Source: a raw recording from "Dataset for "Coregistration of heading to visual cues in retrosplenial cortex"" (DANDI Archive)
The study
The authors image calcium activity in posterior dysgranular retrosplenial cortex of awake, head-fixed mice inside a round, air-floated chamber with visual cues on its wall, and ask how this cortex aligns the sense of heading with visual landmarks. Heading changes when a motor turns the chamber, the mouse moves it, or the mouse itself is turned.

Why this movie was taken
It is one of many recordings, not chosen for what it shows. Female mouse SKKS126 (TITL-GCaMP6s, Slc17a7-Cre) moves the chamber with its paws. Excitatory neurons express GCaMP6s, brighter when calcium rises with firing. One two-photon panel, 1.63 µm per pixel (about 780 µm across), 0 to 59.6 s, 150 frames about 0.4 s apart; timing assumes 10 raw frames/s as in the paper, though the file states about 20. Recorded floor speed is 0-4 mm/s until about 36 s, then 39-79 mm/s. Heading stays near 282-294° until about 30 s, briefly reads 256° at 31.5 s, and varies widely from about 39 s. Cue positions are not recorded. Four raw frames are averaged per frame, centrally cropped, smoothed, at fixed contrast; sideways motion is corrected, but focus shifts and bleaching are not.

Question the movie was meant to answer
Which neurons change brightness, when, and does their activity relate to the animal's heading or movement?

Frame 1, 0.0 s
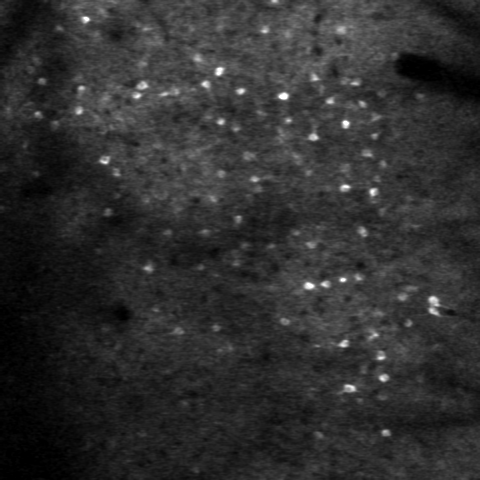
The excitatory neurons of dysgranular retrosplenial cortex help turn what the mouse sees into a sense of where it is facing. In other work, this area receives visual input and head-direction signals from the thalamus, and some of its cells fire over a limited range of headings or when a landmark occupies a particular part of view. Spikes open voltage-gated calcium channels, and GCaMP6s brightens as it binds the calcium that enters, fading over a second or more, so each soma reports recent firing rather than single spikes.

Here several dozen somata stand out from a diffuse glow of dendrites and axons, while blood vessels, which lack the indicator, run through as dark gaps, including a wide one and a small one beside a pair of bright cells. Some somata look like rings, as expected when GCaMP stays out of the nucleus.

The mouse is nearly still, with heading close to 290°, so its view should be almost constant. The brightest cells, including several in a short row, may be firing at this heading, but strong expression would look the same. Only changes over time, and later across headings once the chamber moves, can separate these.

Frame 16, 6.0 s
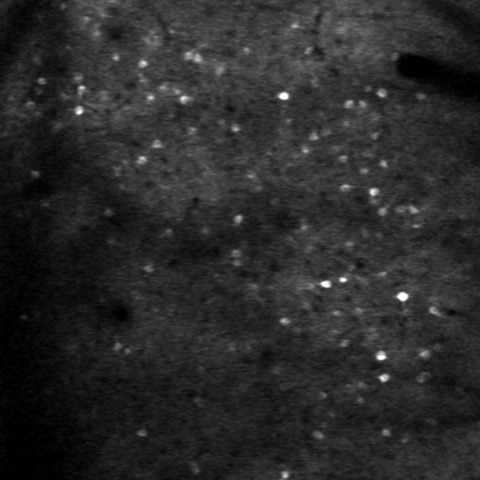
The set of active excitatory neurons turns over even though heading and view barely change. The leftmost cell of the short row loses more than half its signal by 2 s and is near background by about 5 s, a smooth decline expected when firing stops and GCaMP6s loses its calcium. Its neighbour brightens by 0.8 s, and although it and the third cell both dip near 5 s, both recover by 6 s, so the row does not act as one unit. A soma between the row and the bright pair lights up by 1.2 s and stays bright, suggesting repeated spiking, while the upper cell of the pair fades over several seconds. Other cells higher in the field peak near 4 s and are already waning.

These changes are staggered and opposite in direction among nearby cells, rising quickly and fading slowly as calcium signals do, so a focus shift is unlikely to explain most of them. Steady heading cannot drive this turnover alone; eye movements, arousal or recurrent cortical activity probably contribute. The soma bright throughout could be firing steadily or simply express more indicator.

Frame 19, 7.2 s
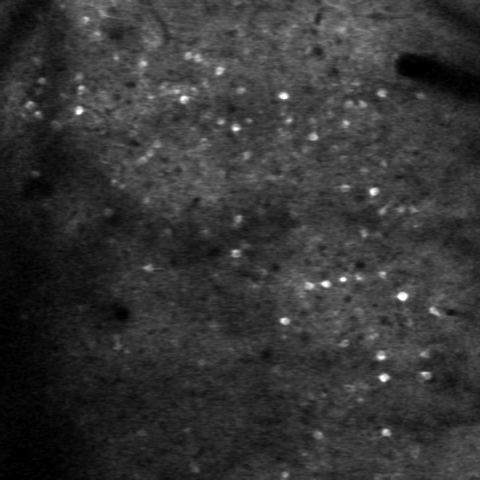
A fresh group of excitatory neurons becomes active while others fall silent, still with the mouse nearly motionless. The leftmost cell of the short row, which had gone quiet, begins to brighten at 6.4 s and is bright by 6.8 s, as expected if a new burst of spikes reloads GCaMP6s with calcium. Its two bright neighbours were already lit, so the row still does not switch on as one unit. A soma below the row and several higher in the field also brighten, while a small cluster in the upper left keeps fading and the upper cell of the bright pair stays near background.

The neuropil glow then rises by about a third between 6.4 and 7.2 s, in similar proportion over the whole field, perhaps from shared input to dendrites and axons, as a shift in arousal could produce. However, a thin vessel near the top changes outline, so a slight focus shift may contribute to the glow and to faint newly visible cells. The row cell's return shows that a neuron can be recruited twice at almost the same heading.

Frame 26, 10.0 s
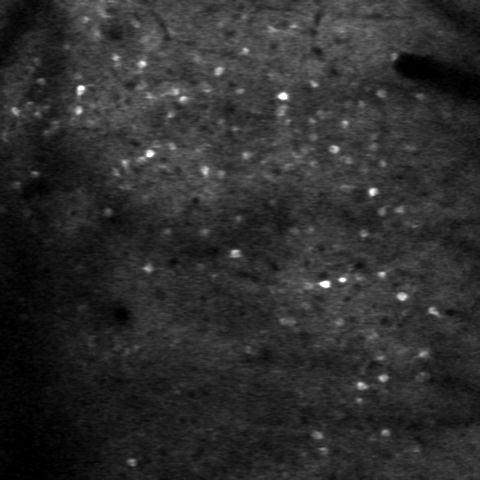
The active set of excitatory neurons turns over again, and the broad rise in neuropil glow now peaks and reverses while the mouse remains almost still. The glow tops out at 7.6 s, drops by 8.4 s, makes a smaller rebound at 9.2-9.6 s and falls again by 10.0 s, so shared input to dendrites and axons probably comes in pulses. The leftmost row cell and the soma below the row decline throughout. The second row cell instead brightens by 9.2 s and the third recovers at 8.8 s, so neighbours continue to behave independently.

Other neurons are recruited in sequence: one left of centre in the upper field jumps to bright at 8.4 s, while the glow is falling, another to its right builds by 9.6 s, and one beside the lower-right bright cells appears at 9.2 s as those cells wane. A soma at the far upper left then lights up sharply at 9.6 s. The soma between the row and the bright pair, lit since 1.2 s, also dims, which fits a long burst ending.

A slight focus shift could add to the common dimming, but the main vessels hold their outlines and steady somata stay sharp. Internal state or eye movement may drive the turnover; heading barely changes.

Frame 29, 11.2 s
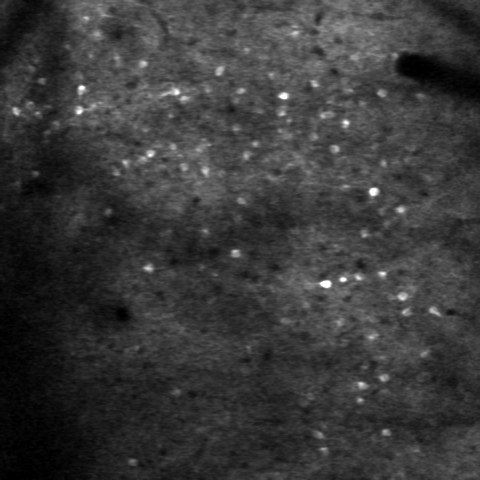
The retrosplenial network enters a second large rise in activity, about 4 s after the first, with the mouse still almost motionless. Neuropil glow stays low to 10.4 s, then climbs by about a third through 11.2 s across the whole field, consistent with renewed shared input to dendrites and axons.

Particular neurons join it. A soma at upper right of centre brightens sharply by 10.8 s and stays lit, as does a previously weak cell just right of the row's bright pair, while the row's leftmost cell remains dim this time. An already active neuron higher up on the right brightens again at 11.2 s. Meanwhile the upper-field cell left of centre that was recruited at 8.4 s fades, so excitation is not uniform.

An upper-left soma shows a bright process, probably a dendrite. Thin vessels near the top change slightly, so focus may add to the glow. With heading steady, arousal or eye movement remains a plausible but untested driver.

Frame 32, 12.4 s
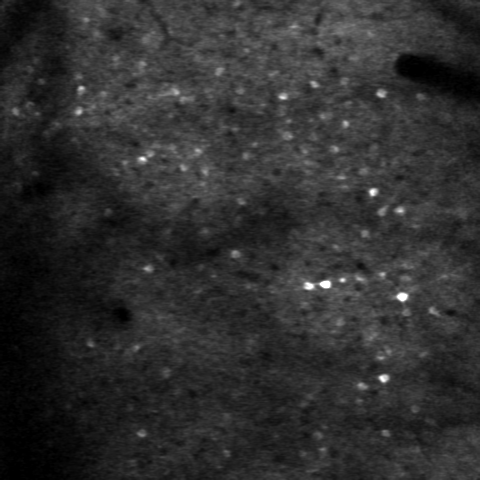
The second broad rise subsides, but a few excitatory neurons become strongly active as it ends. From 11.6 to 12.4 s the neuropil glow falls across the field, and many upper-left somata dim with it, as does the bright process there, consistent with waning shared drive and calcium clearance. One of the brightest upper-field somata, lit since the start, is also clearly declining, which fits an end to its sustained firing.

Against this decline, the soma to the right of and below the row brightens again, and another farther down joins by 12.0 s; both stay bright. The row's leftmost cell then jumps from near background to bright within one frame, at 12.4 s, probably after a burst of spikes. This third activation comes as the glow falls, whereas its first return came just before a rise, so broad network drive alone does not explain when it fires. In the upper-left cluster, one cell brightens while its close neighbour fades.

A thin upper vessel sharpens, so a small focus shift may contribute to the common dimming, but it hardly explains these opposite changes. Heading is still steady, so these cells' tuning remains untested.

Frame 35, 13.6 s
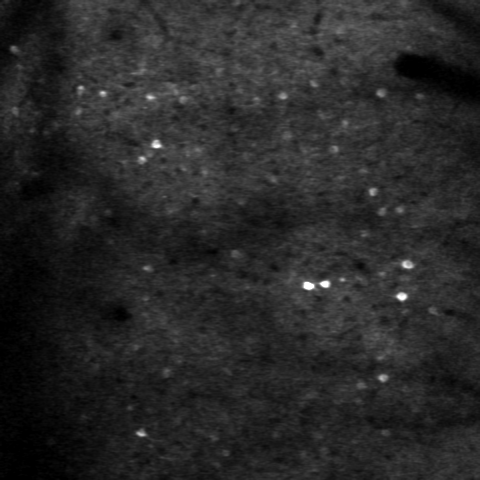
Excitatory activity narrows to a small set of neurons as the second broad rise drains away. The neuropil glow and many somata on the right keep dimming gradually through 13.6 s, including the strongly active cell farther down, as expected when firing slows and GCaMP6s releases its calcium.

Against this decline, a ring-shaped soma to the right of and above the row emerges at 12.8 s and brightens at each step, probably from repeated spikes, while the cell just below it stays bright. The row's leftmost cell brightens further at 12.8 s and holds, so its third activation is sustained. In the upper-left cluster, another cell switches on by 12.8 s as the one that led at 12.4 s fades; activity has shifted between neighbours, though that does not show that one drives the other.

By 13.6 s several more upper-left somata stand out without a matching neuropil rise. Such selective recruitment argues against focus alone; with heading steady, its driver remains unknown.

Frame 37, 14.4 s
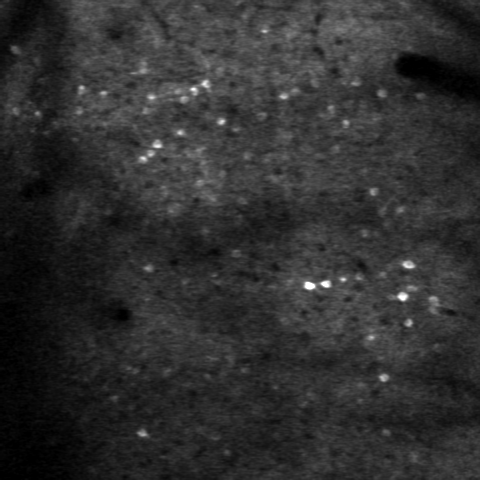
The excitatory network begins a third large rise in activity, roughly 3.5 s after the second, with the mouse still nearly motionless. Two neighbouring upper-left somata and one below and to their right begin to brighten at 14.0 s, then all three become bright by 14.4 s, as expected when several spikes load GCaMP6s with calcium. Others switch on mostly within that last step: a cell between members of the established upper-left cluster, another just above the cluster, and two below the row on the right. The pair beside the small vessel also returns faintly.

Neuropil glow rises together with these cells at 14.4 s, by about a sixth over the whole field, suggesting shared excitation. The cluster's brightest cell instead dims, and the row's bright pair barely changes, so recruitment remains selective. Thin upper vessels and a fine process shift in visibility, so focus may contribute. The large rises have begun about 3.5 s apart at steady heading, with a smaller one between, which favours fluctuating internal state or eye movement over a heading change, though neither was measured here.

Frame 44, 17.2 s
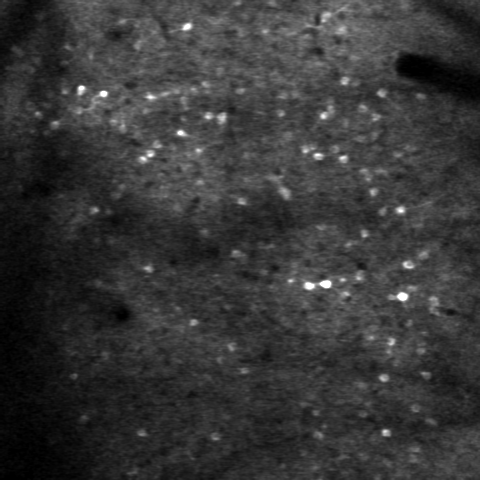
The third rise continues in two steps while the active population changes broadly beneath it. Neuropil glow peaks at 15.2 s, eases at 15.6 s, then climbs to a higher peak at 17.2 s, consistent with renewed shared excitation. By 16.0 s many excitatory neurons have lit up across the upper field and right side, including an elongated cell near the centre with a thick process, probably its dendrite. Meanwhile two neighbouring upper-left somata recruited at 14.0-14.4 s fade, as does a lower-right cell, whereas another recruited then strengthens.

So many appearances within 0.8 s could partly reflect a focus shift, though the brightest row pair and other lasting somata remain visible and the losses are gradual, as calcium clearance would be. Later recruitment is better evidence for firing: one right-centre cell is bright by 16.0 s, its neighbours on either side join by 16.8 s, and a cell below and to their right brightens through 17.2 s as the one just above it dims. A soma at the top also becomes bright by 16.8 s. Such staggered, opposite changes suggest that activity is passing between subsets, although the mouse is nearly still and its heading nearly constant.

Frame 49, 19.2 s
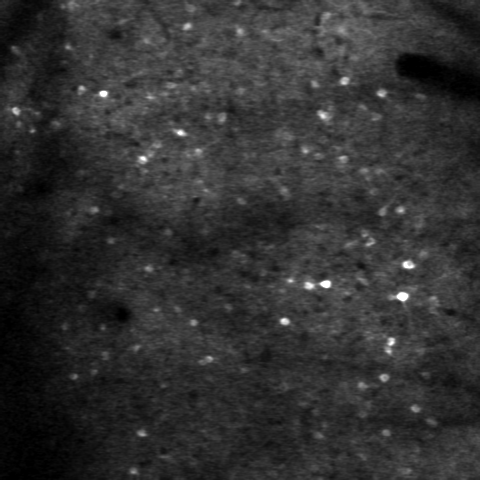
Activity moves away from the neurons recruited during the last broad change and into a scattered new set, while heading hardly varies. The right-centre trio wanes, its middle cell earliest, and the elongated central cell fades gradually with its process; both are consistent with firing slowing and GCaMP6s losing calcium.

Meanwhile a ring-shaped soma right of and above the row strengthens by 18.0 s and stays bright, probably from repeated spiking. A hollow-looking cell farther up emerges over 17.6-18.0 s, and the lower member of a close pair below the row on the right joins by 18.0 s. A soma just below the row then goes from background to bright in one step at 18.8 s and holds, as expected after a burst, and one at the far left brightens by 19.2 s.

The first of these gains come as neuropil glow eases, but the soma below the row switches on as the glow peaks again at 18.8 s, before falling sharply by 19.2 s. Shared drive therefore accompanies some recruitment and not the rest. This pulse follows the last by only about 1.6 s, so intervals vary. The large vessel keeps its outline, but slight focus drift could still add to the gradual losses.

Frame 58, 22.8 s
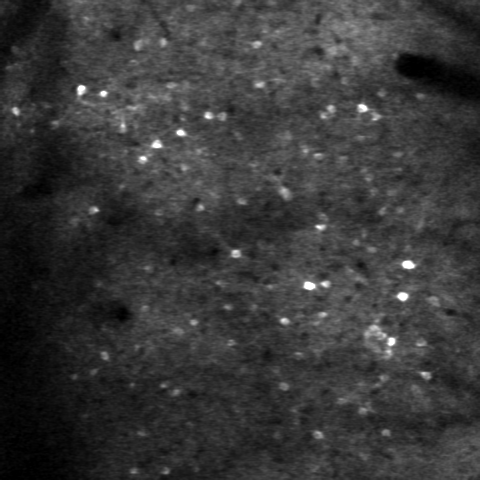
Excitatory activity shifts to another subset, then a broad rise sweeps the field and a local patch lights up with it, while the mouse stays nearly still. The row's leftmost cell strengthens by 20.0 s and holds as its neighbour, the second cell, wanes and the third fades to background, consistent with neighbours getting different input.

From 20.4 to 20.8 s a soma above the row, several in the upper field and the elongated central cell brighten almost together, and most persist. Several of them, including the elongated cell, also lit up together at 16.0 s, so this could be a recurring ensemble or a return to a similar focal plane.

Later gains are harder to blame on focus alone: two upper-left somata become bright by 22.4 s, probably from bursts. Neuropil then rises by about a third over the whole field between 22.0 and 22.8 s. Beside the lower-right pair, a lobed patch about 40 µm across appears faintly at 22.4 s and brightens abruptly at 22.8 s, beyond this rise. It is larger than one soma, so it may be calcium entry into clustered dendrites or several small cells; the frames cannot say which.

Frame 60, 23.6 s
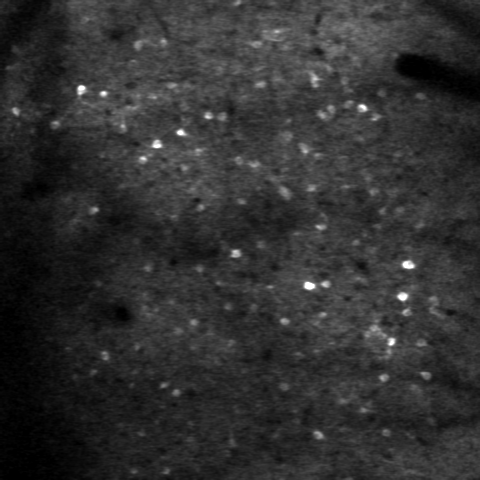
The surge around the lobed patch proves brief: the patch dims stepwise from 22.8 to 23.6 s, and the field-wide neuropil glow, still high at 23.2 s, drops sharply by 23.6 s, with the bright soma at the patch's edge losing less. The patch loses about half of its extra signal within 0.8 s, which fits one short burst of calcium entry followed by clearance, rather than sustained firing, though it still does not separate clustered dendrites from several small cells. A soma above the row fades too, while a fine curved process, perhaps its dendrite, becomes visible at 23.2 s.

Against this decline, other excitatory neurons are recruited. A soma just below the lower of two very bright cells on the right emerges by 23.2 s and holds, as does one below the patch. Several upper-field structures, including an elongated one, appear mainly at 23.6 s.

The two upper-left somata recruited at 22.4 s stay bright. Because so many faint outlines appear as others dim, slight focus drift may contribute; heading remains nearly constant, so it cannot readily explain the turnover.

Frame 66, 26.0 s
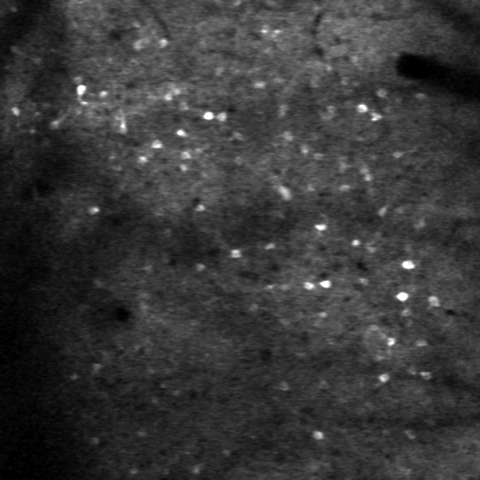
Activity passes between neighbouring neurons, then a new broad rise begins across the field. In the row, the second cell becomes bright by 24.4 s and the leftmost weakens gradually to 26.0 s, reversing their earlier balance and again suggesting that they receive different drive. Two upper-left somata, one above the other, also emerge by 24.4 s and outlast that step, as expected after bursts.

From 25.2 to 26.0 s, the elongated central cell strengthens, a soma above the row becomes bright, and a small one to its right builds. The left member of an upper-field pair then brightens well beyond its partner. Neuropil everywhere brightens over the same period, and fine upper-left processes, probably dendrites, light up with it from 25.6 s, consistent with shared excitation.

Many faint lower-field somata disappear early while thin upper vessels sharpen, so a focus shift probably contributes there. It explains the later, selective gains less well. Heading remains nearly constant, so tuning is still untested.

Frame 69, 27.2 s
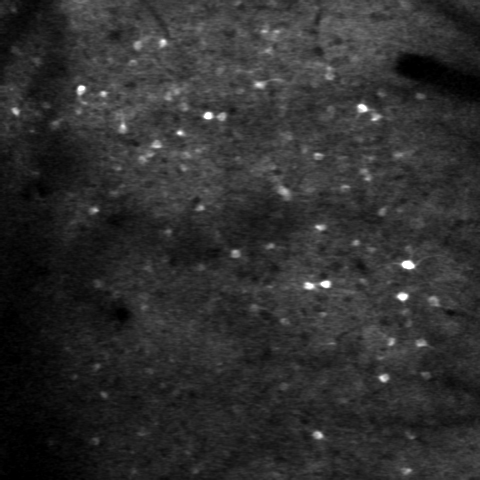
The broad rise proves short-lived, and activity narrows to selected excitatory neurons. The neuropil glow falls across the field from 26.4 to 27.2 s and the fine upper-left processes dim with it, as expected when shared drive wanes and calcium clears. The soma above the row and the small one to its right lose signal, while the left member of the upper-field pair stays bright, so decay is not uniform. A lower-right soma even brightens at 26.4 s before it starts to fade.

Against this decline, the upper of the two very bright right-hand cells brightens slightly at 27.2 s as thin processes become visible on both sides. An upper-field soma likewise brightens with a curved process, and the row's leftmost cell strengthens beside its still-bright neighbour. Bursts could load calcium into somata and neurites together, but these fine processes emerging in the same step could also reflect slight focus drift and a darker background. Heading is still nearly constant, leaving internal state or eye movement as untested explanations.

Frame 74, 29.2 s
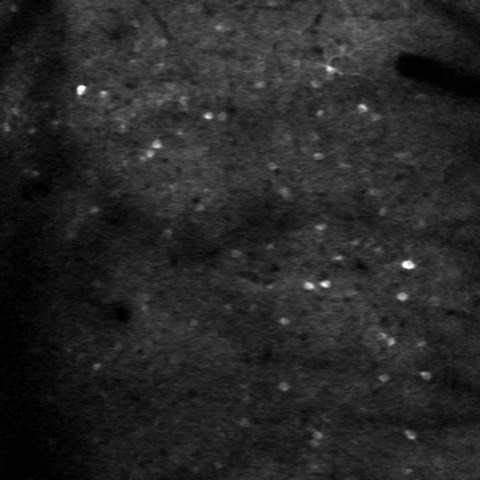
A single excitatory neuron near the top, beside the large vessel, lights up along with its branches while much of the field quiets. Faint processes appear at 28.4 s, then by 28.8-29.2 s a bright centre and several radiating processes, some reaching roughly 80-100 µm, stand out. They are probably dendrites. A burst whose spikes travel back into dendrites, or dendritic spikes, could load calcium throughout the cell; a focus shift bringing the arbor into plane remains possible, since vessel outlines nearby also change.

Elsewhere, two neighbouring upper-left somata brighten by 27.6 s and hold until 28.8 s before waning. A soma below the row is recruited by 27.6 s and then partly fades, and two in the lower right strengthen as another nearby dims. The elongated central cell loses signal gradually. The processes at the very bright right-hand cell vanish while its soma stays bright. Heading still hardly varies, so none of this demonstrates heading tuning.

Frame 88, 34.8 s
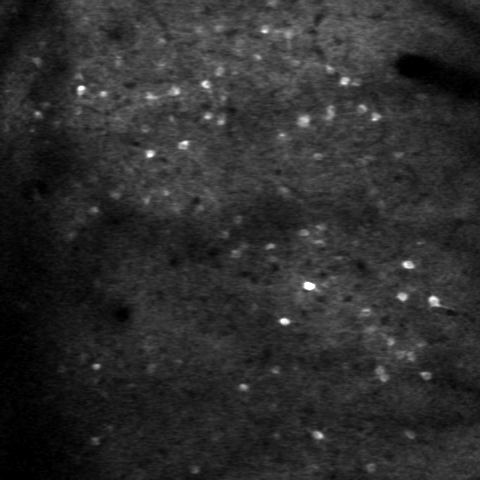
The excitatory neurons pass activity to a new group around the first brief departure in recorded heading, to 256° near 31.5 s, though floor speed stays low and a tracking error is possible. The neuron with radiating dendrites loses their glow by 31.2 s while its soma fades more slowly, which fits calcium clearing after a short burst, although focus could contribute.

At 30.4 s, before that excursion, several upper-field cells and the elongated central cell brighten together, as some of them did at 20.4 s. The left members of two upper-field pairs peak at 30.8-31.2 s; the right-hand pair's other cell strengthens through 32.8 s, then outlasts its partner. A rounded soma between the pairs and another left of centre switch on together at 32.0 s, decay, and switch on together again at 34.8 s, so they probably share input. One near the large vessel follows at 32.8 s. The row's leftmost and second cells have dimmed by 31.2 s, yet only the leftmost returns, very bright from 33.6 s. A right-hand cell also lights up with a process, probably a dendrite.

Upper-field neuropil rises again from 34.4 s. Some recruits could reflect the heading excursion, but similar turnover occurred at steady heading; one excursion cannot establish tuning.

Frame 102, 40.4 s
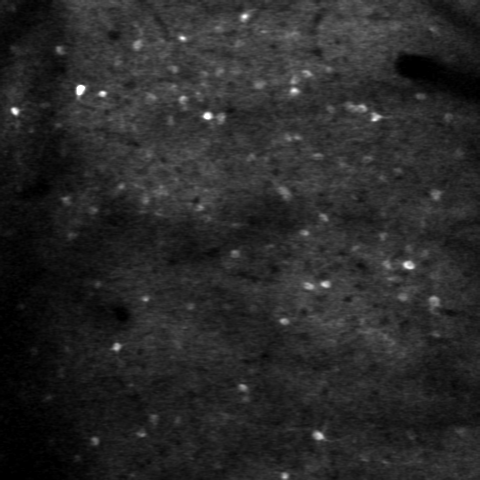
The mouse starts moving the chamber at about 36 s, and the active population reorganises around that time without a general rise. Just before, at 35.6 s, the upper-field neuropil surge peaks with several somata, including a tight cluster left of centre. By 36.8 s most of these have dimmed, including the rounded soma recruited at 32.0 s, as expected when a shared burst ends and calcium clears.

Other excitatory neurons then gain. A far-left soma emerges by 36.4 s and stays bright, and an upper-field soma left of centre strengthens to a peak near 39.6 s. The row's second cell joins the leftmost by 37.6 s, but both weaken by 40.4 s, while a bright upper-left soma strengthens again from 37.6 s. Several upper-right cells brighten at 38.8-39.2 s with a modest neuropil rise, as recorded heading goes from 293° to 55°.

Much of this recruitment precedes the wide heading swings from about 39 s, so movement, arousal or changing visual input are plausible drivers. The large vessel holds its outline, though movement could shift focus slightly. One movement onset cannot separate these from the earlier spontaneous turnover.

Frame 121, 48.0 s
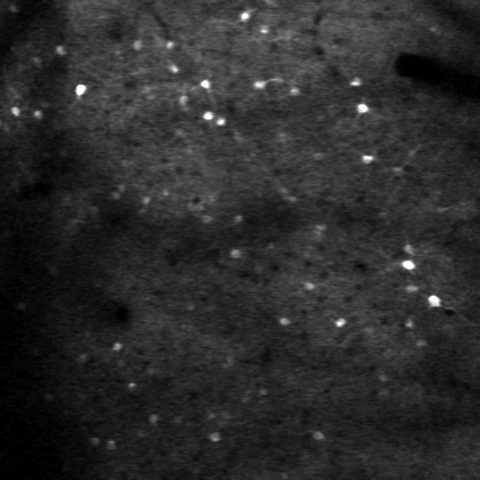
The excitatory network quiets widely while the mouse keeps moving the chamber, then rebuilds with a largely different active set. From 40.4 to 42.8 s most somata fade gradually, and the number standing out falls by about half, as expected when firing slows and calcium clears, so running alone does not hold activity up.

Recruitment then comes in steps. From 43.2 to 44.0 s two adjacent upper-field somata and one above them become bright, followed by a far-right cell with a process, probably a dendrite. A soma just below the field's centre flares at 45.6 s and wanes. By 46.4 s three upper-right cells have switched on, and a right-hand cell that had nearly faded returns; they dip and brighten again at 48.0 s, when an upper-field cell shows a curved process.

Heading-tuned cells would produce such a sequence as heading varies. However, upper-right cells gained at 46.4 s, near a reading of 166°, and again at 48.0 s, near 299°, so a single preferred heading does not explain both gains simply. Similar turnover occurred at steady heading, and arousal remains possible. The large vessel holds its outline, but slight focus shifts could contribute to the shared fade.

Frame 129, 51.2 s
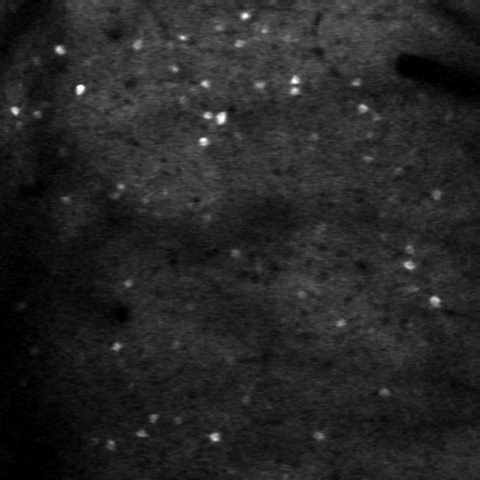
Activity leaves the upper-right neurons recruited at 46.8 s and passes to a small upper-field group while the mouse keeps moving the chamber. Those upper-right cells and the two very bright right-hand cells lose signal overall by 51.2 s, as expected when firing slows and GCaMP6s releases calcium.

The new recruits join in sequence. An upper-field soma strengthens at 48.4 s, and another directly above it goes from background to bright at 50.0 s and holds. In the adjacent pair left of centre, the left member wanes while the right dips, then brightens and enlarges from 49.6 s, perhaps because an overlapping neighbour joins it. A soma below them appears faintly at 49.6 s and becomes bright by 50.8 s.

The curved process fades by 49.2 s and partly returns at 50.0 s with other faint structures, so focus may be shifting slightly. Focus explains the sustained, opposite changes among neighbours less well. A changing heading or view could select these cells, but without a repeat visit their tuning remains unresolved.

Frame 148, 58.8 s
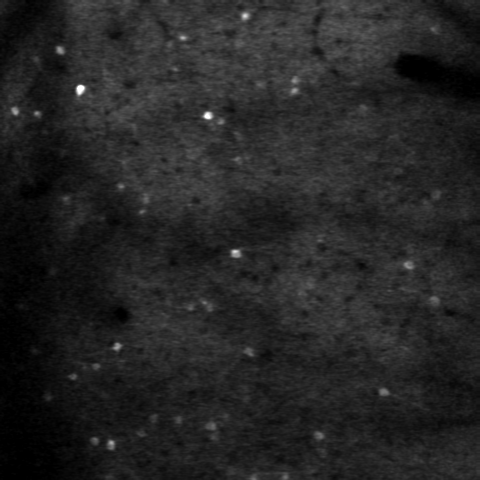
A group of neurons goes silent and is recruited again while the mouse keeps moving the chamber. The stacked pair in the upper field and two cells to its right and below, waning at 51.2 s, are nearly gone by 53.6 s, light up again together at 56.0-56.4 s and fade by 58.8 s. A soma just below the field's centre does the reverse, bright at 53.6 and 58.8 s and weak at 56.4 s; several others that switch on with it at 53.2 s do not return with it. The step at 56.0 s is sharp, with many somata and the neuropil rising together, consistent with shared input.

In the adjacent pair left of centre, the right member loses its upper part by 53.6 s, supporting an overlapping neighbour that has gone quiet. The left member then becomes the brighter and stays lit as the common signal falls.

The upper stacked cell switched on at 50.0 and 56.0 s, soon after heading readings of 169° and 175°, as a heading-tuned cell might. Two repeats, sampled every 1.5 s during fast turning, are too few, and a synchronous rise could equally reflect arousal or movement. Gains are abrupt and losses gradual, which favours calcium over focus shifts. Tuning remains unresolved.

